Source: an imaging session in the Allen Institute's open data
# A change the legs report and the tongue misses: a column of visual cortex during training

By its score, this mouse had hardly learned its task. It was meant to lick when a flashing picture changed, and it did so in time on only 11% of changes. Yet on most of the changes it "missed", it braked hard in mid-run, starting within a fifth of a second.

Its primary visual cortex signalled the change before the legs did, whether or not the animal responded. After a brake, a band of cells in the lower planes lost a third of its response to the next flash, and cells that normally mark each picture in the blank between flashes lost half their activity.

## The circuit and the experiment

Primary visual cortex (V1) is the first cortical stage of vision. In the textbook circuit, input from the thalamus arrives mainly in layer 4 and passes up to layers 2 and 3. Layer 5 sends output to targets below the cortex, among them the superior colliculus, a midbrain centre for orienting and freezing. Responses weaken when a stimulus repeats, and they depend on whether the animal is moving.

The mouse, a female of about six months, made a calcium indicator in the cell bodies of both excitatory and inhibitory neurons, which cannot be told apart here. A two-photon microscope followed 3,603 neurons about 11 times a second. They lay in eight planes stacked under one patch of V1 400 µm wide, at nominal depths of 38 to 274 µm. "Activity" below means firing estimated from each cell's fluorescence.

The session belongs to the training stage in which natural pictures are introduced. For an hour, one of eight pictures flashed for 250 ms, with 500 ms of grey between flashes. After several repeats the picture changed, and a lick 150–750 ms later earned water. Licking early postponed the change, and 21 unscored changes came with free water. Five minutes of blank screen came before and after the task, and ten showings of a 30-second film closed the session. The mouse ran on a disc for 87% of the task, at a median of 39 cm/s.

All measurements come from this one session. Other work and guesses are marked as such.

## 1. A missed change is often a detected change

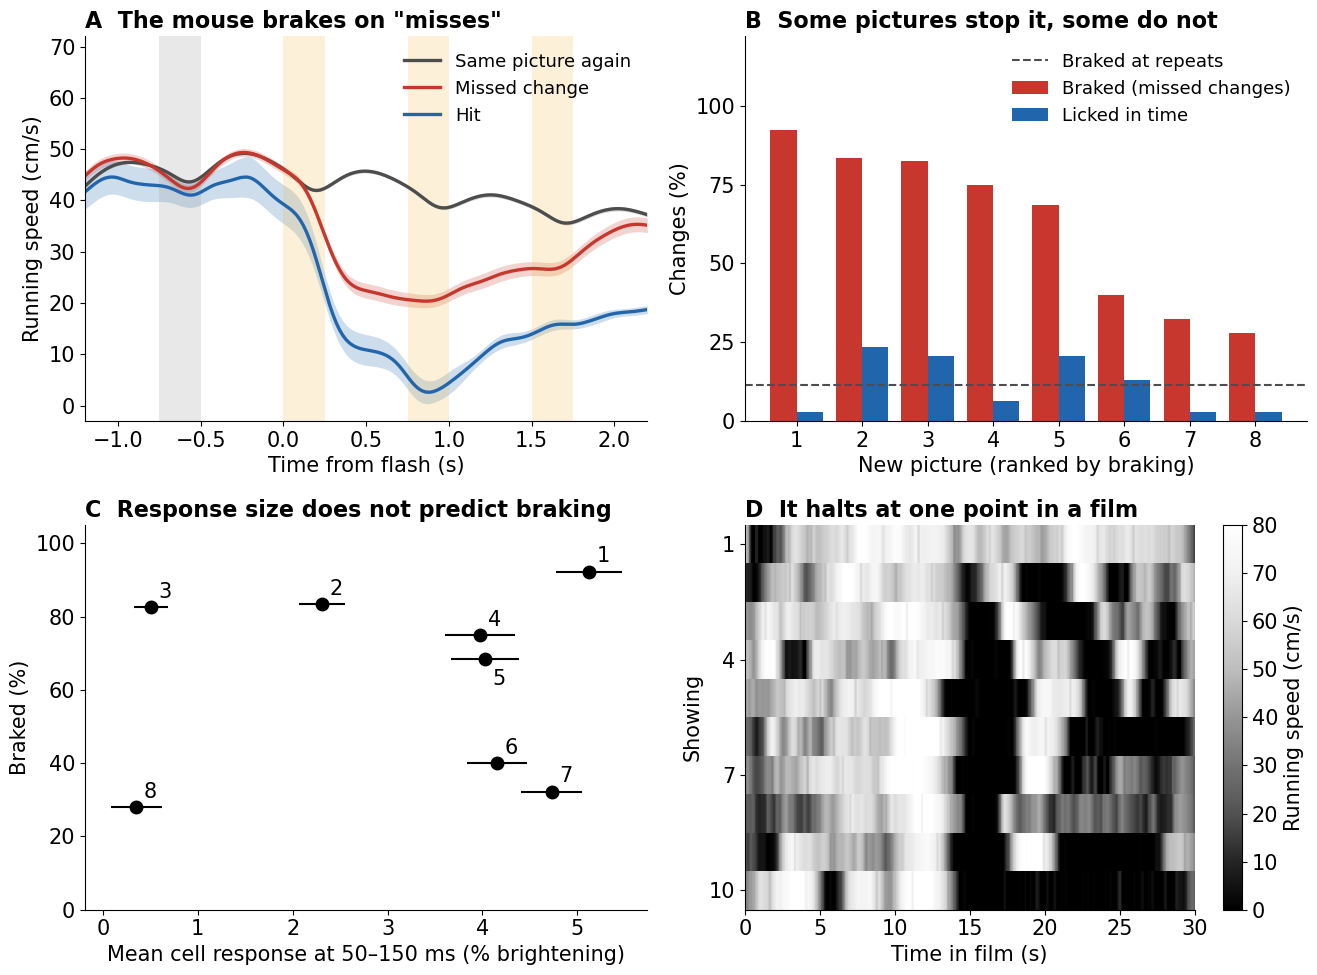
*A: running speed around a flash; yellow bands mark flashes of the new picture on change trials. B: braking and licking for each picture. C: braking against the early V1 response, with pictures numbered as in B. D: running during the film; black is standing still.*

The mouse licked in time on 30 of 263 scored changes. That is little better than its rate on sham changes (3 of 38) or ordinary repeats (6%).

Its legs did far better. Call it a brake when a mouse running faster than 20 cm/s loses more than half its speed in the following second. The mouse braked on 62% of 201 missed changes that found it running, against 11% of repeated flashes and 2 of 31 sham changes. Averaged over all 201, speed fell from 48 to 22 cm/s. The slowing began 150–180 ms after the new picture appeared, whereas successful licks came at about 550 ms.

Braking was linked to licking but did not need it. A late lick followed within three seconds on 52% of braked misses and only 10% of the others. Even among misses with no lick at all, 47% had a brake.

The identity of the new picture mattered greatly. The most effective picture produced a brake on 92% of misses and the least effective on 28%, and the pattern held between the two halves of the hour (correlation 0.89). The picture that stopped the mouse best earned only one hit. Braking on misses also faded, from 79% in the first quarter of an hour to 43% in the last.

Slowing after a change is known in mice trained on this task (Garrett et al., 2020, eLife). Here it stands largely apart from successful licking. It could be an innate arrest at something new, or the first step of a learned approach to the spout that the mouse often failed to finish. Either way, this animal's low score mainly reflects how it acted on what it saw.

## 2. V1 signals the change first, but its response size poorly predicts the brake

Between 50 and 150 ms after a change, before the brake took hold, the pattern across cells identified the new picture on more than 99% of held-out trials. The same early pattern distinguished a change from a repeat with a score of 0.93, where 0.5 is chance and 1 is perfect. Just before the flash the score was 0.52.

This signal was almost indifferent to what happened next, scoring 0.91 on hits and 0.94 on misses (0.95 with a brake, 0.92 without).

Other work suggests a simple mechanism for the brake: stimulating the projection from V1 to the superior colliculus makes mice freeze (Liang et al., 2015, Neuron). Yet here the biggest cortical volleys did not reliably give the most stops. One picture brightened the average cell by only 0.5% in the early window and stopped the mouse on 83% of misses. Another brightened it by 4.7% and stopped the mouse on 32%. Across the eight pictures, the correlation between response size and braking was 0.09.

For a given picture, trial-to-trial differences in the early change signal predicted braking only weakly (correlation about 0.15, and under 0.1 for the signal up to 125 ms). The link reached about 0.2 at 100–190 ms and grew afterwards, but by then the movement was under way, so cause and effect cannot be separated. Pictures whose change was more distinct in the pattern of cells tended to produce more braking (0.54), though eight pictures are too few to establish or exclude such relations.

The likeliest reading is that V1 makes the change available on nearly every trial and that something downstream decides whether to act. However, the cells that project to the colliculus were not identified, and the features that stop the mouse may fall outside the small part of each picture that this patch sees.

## 3. The column is layered in timing and in sensitivity to change

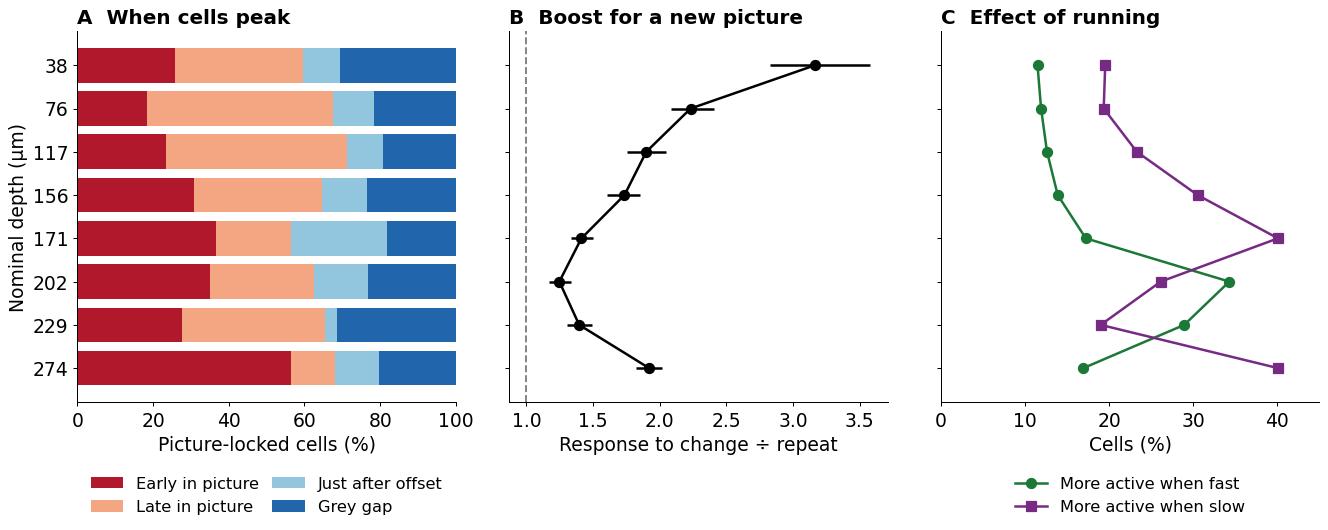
*A: the part of the flash cycle in which cells are most active. B: activity at a change divided by activity at the flash before it, with 95% intervals. C: cells whose overall activity during the task rises or falls with running speed.*

Nearly all cells, 94%, had a repeatable pattern of activity across the pictures and the flash cycle; with flash times shifted, 0.3% did. The proportion rose from 71% in the sparsely populated top plane to about 97% in the lowest three.

A new picture evoked 1.6 times the activity of the repeat before it. The boost was 3.2-fold at 38 µm and 2.2-fold at 76 µm, fell to 1.25-fold at 202 µm, and recovered to 1.9-fold at 274 µm. The same U shape appeared when the mouse ran straight through the change, and among cells matched for overall activity. Measured from the preceding grey, the boost is larger at 229 µm but still lowest at 202 µm.

The boost belonged mostly to cells that liked the new picture. A cell's response to its best picture doubled when that picture was new, while its response to its worst rose by about 14%. On trials without a brake, the boost was gone by the second flash. This fits fast, picture-specific adaptation, perhaps through depression of recently used synapses, better than a uniform alarm signal added to all cells.

Timing also changed with depth. In picture-driven cells, fluorescence was halfway to its peak roughly 40 ms after picture onset at 171 µm and 60 ms after it at 274 µm. In between, at 229 µm, it climbed more gradually and took about 110 ms. A quarter of responsive cells at 171 µm peaked just after the picture vanished, against 3% at 229 µm. At 274 µm, 57% peaked early in the picture, and cell bodies were larger than at 202 µm (119 against 81 µm² in cross-section).

Taken at face value, these depths would lie mostly in layers 2 and 3. But a fast, weakly adapting band above a slow band, with large fast cells beneath, resembles layer 4 lying over layer 5. My guess is that the planes span more of the cortex than their nominal depths imply. No anatomical marker was available to check this.

## 4. Nearly a quarter of the cells fire when the picture is gone

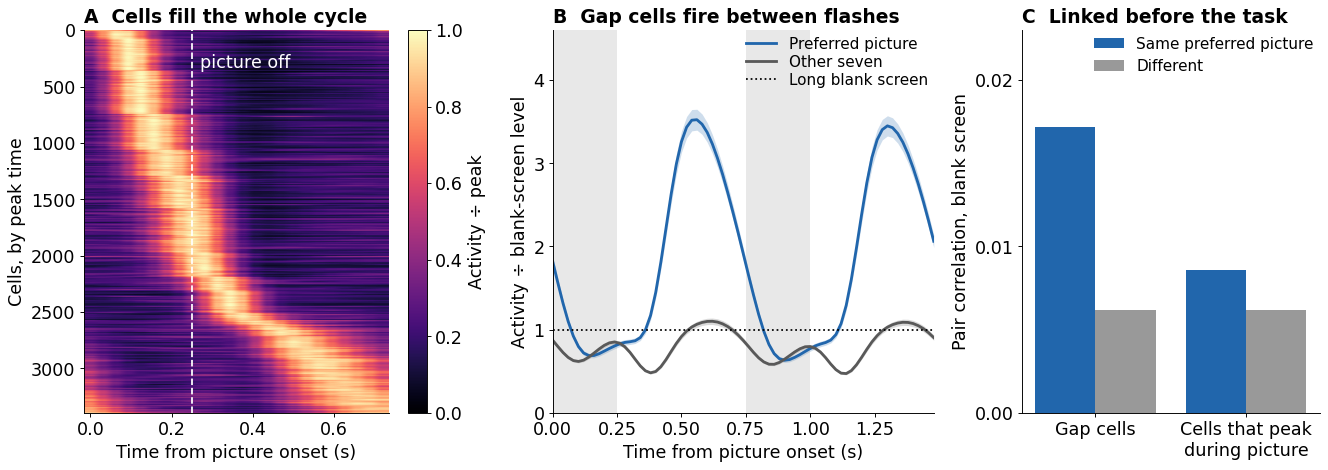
*A: each cell's response to its best picture, ordered using separate trials. B: average activity of gap cells; grey bands are flashes. C: correlations between pairs of cells on the blank screen before the task.*

Of the responsive cells, 65% peaked during the picture or as it ended, and 12% peaked just after its offset. The remaining 23%, about 780 neurons found at every depth, peaked in the grey gap, at least 170 ms after the picture had gone. I will call them gap cells.

Gap cells were selective for the picture just seen. After its preferred picture, the average gap cell was three times as active as on a long blank screen, peaking about 300 ms after offset. After the other seven pictures it merely returned to its blank-screen level. From the last 200 ms of the gap, these cells alone identified the preceding picture on 91% of held-out flashes.

This is not the tail of an earlier response. During flashes, preferred or not, the average gap cell was slightly less active than on a blank screen. What a gap cell preferred in the gap said little about what it preferred during the flash (correlation 0.14). The signal was about fifty times larger in the cell bodies than in the surrounding tissue. Nor did it have to build up over repeats: when the mouse kept running, it was at full strength after the first flash of a new picture.

V1 therefore represents each picture twice, first in one set of cells and then in a largely different set. Other work has found a late wave of V1 activity beginning about 0.4 s after a flash of light (Minamisawa et al., 2017, eNeuro). The gap cells may be a picture-specific form of that wave, produced by rebound from inhibition or by an afterimage inherited from the retina. Their activity could let the next flash be compared with the last, but nothing here shows that the mouse uses it.

## 5. After a brake, picture signals briefly weaken

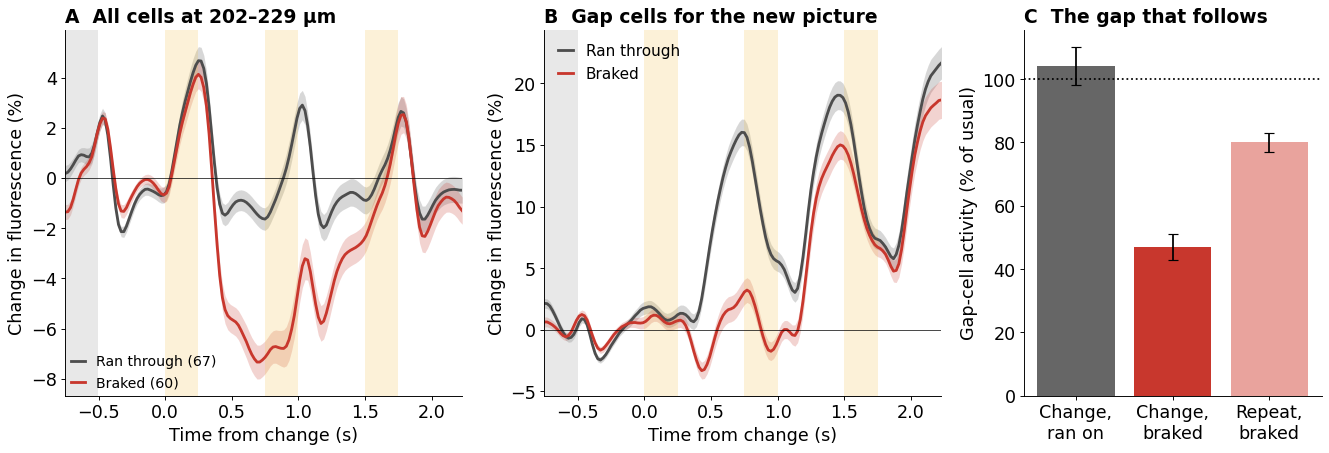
*A and B: missed changes with no licking and no reward, split by whether the mouse braked. C: activity of the current picture's gap cells, relative to steady running.*

Among missed changes free of licks and reward, the mouse braked on 60 and ran through 67. When it ran through, gap cells for the new picture reached 104% of their usual activity in the following gap. When it braked, they reached 47%. The two groups differed in their mix of pictures, but harder braking went with weaker gap activity even for the same picture at a similar time in the session (correlation −0.44).

The next flash was affected too, most strongly in the band at 202–229 µm. These cells gave 68% of their usual response after a brake, against 102% after running through. The top three planes gave 78%. Total activity at 156–171 µm and 274 µm held at 95%, though even there the cells that preferred the picture fell to 72% and 84%. One flash later the whole population overshot to 127%, mostly through cells that did not prefer the picture. On rewarded hits, the second flash evoked only 60% of the usual activity across all planes.

The loss of running probably explains much of the weakening. When the mouse stood still during repeats, gap cells gave 63% of their running activity and the band gave 76%. Yet when it had only just braked during repeats, they kept 80% and 92%, so a stop triggered by a change seems to act faster or more strongly. Closed eyes are an unlikely cause, because the second flash still identified its picture on every braked trial. A general dimming of the tissue is also unlikely, because the band's least active cells dimmed only a fifth as much as the band did.

My guess is that an abrupt stop withdraws the extra gain that running gives V1, through inhibition or a shift in neuromodulatory drive. An eye movement could contribute, and eye position was not available.

## 6. Running strengthens picture responses, while pauses lift activity in the grey

Running is generally known to raise visual responses in mouse V1, and it did so here. Picture-driven cells responded about 30% less to their best picture when the mouse stood still. The loss was over 40% at 202–229 µm, the band that weakened most after a brake.

Over the whole flash cycle, 20% of cells were more active at higher speeds and 28% at lower speeds, where chance would give 0.2% in all. The excess favouring slowness came from the grey gaps (30% against 12%). It vanished during the flashes, and also when fluorescence was used in place of estimated firing.

The balance shifted with depth (panel C of the second figure). Cells favouring slowness outnumbered those favouring speed by 40% to 17% at both 171 and 274 µm. Only at 202 and 229 µm did cells favouring speed lead, by 34% to 26% and 29% to 19%.

Cells largely kept their preference when there was nothing to see (correlation 0.62 between task and blank screen), but slowness then led at every depth. On the blank screen, 33 spontaneous stops, mostly after the task, raised total activity by about a quarter, and by about half at 156–171 µm. Strongly stop-preferring cells gave large, distinct calcium bursts during pauses, which argues against tissue simply shifting in and out of focus. During the task, spontaneous stops left total activity unchanged, because a 16% fall at 202–229 µm offset rises above and below it.

Running may therefore make pictures stand out, by raising responses to them while lowering background firing. Without a record of the pupil, movement cannot be separated from arousal.

## 7. Gap cells form groups that are present without pictures

Cells shared little of their flash-to-flash variability. The average pair correlated at 0.021, or 0.009 once running and a slow, possibly optical change in overall brightness were set aside.

What remained depended on both tuning and distance. Pairs with very similar picture preferences correlated at 0.022, and pairs with opposite preferences at 0.005. Cells in different planes correlated twice as strongly when within 50 µm of each other horizontally as when more than 250 µm apart (0.014 against 0.006). Yet near and far pairs were equally likely to share a favourite picture, about 13% in both cases. Fluctuations are thus loosely columnar, while preferences are intermingled apart from weak regional biases.

Gap cells stood out. On the blank screen before the session's first picture, gap cells that would later prefer the same picture already correlated at 0.017, against 0.006 for gap cells with different preferences. For cells that peak during the picture, the corresponding figures were only 0.009 and 0.006. The difference was still there after the task.

The correlations are small, but they suggest that gap cells belong to standing groups, tied by mutual connections or common input, which a picture releases when it ends. Whether earlier training shaped those groups cannot be told from one day.

## 8. The film stops the mouse too, without a burst in V1

The closing film offered no reward, yet it controlled the legs with striking regularity (panel D of the first figure). On all ten showings but the first, the mouse slowed from more than 60 cm/s and reached a standstill between 13.3 and 14.9 seconds into the clip. Randomly shifted running records almost never lined up so well (p < 0.001).

No surge in this patch of V1 announced the halt. Activity declined as the mouse slowed, and at 14–16 seconds it reached its lowest level of the film, 48% of the average. It dipped to 74% on the showing without a stop, so both the scene and the stopping probably contribute.

This halt was more gradual than the brake at a picture change and may have a different cause, such as a fall in visual motion. Neither required a large volley from this column of V1.

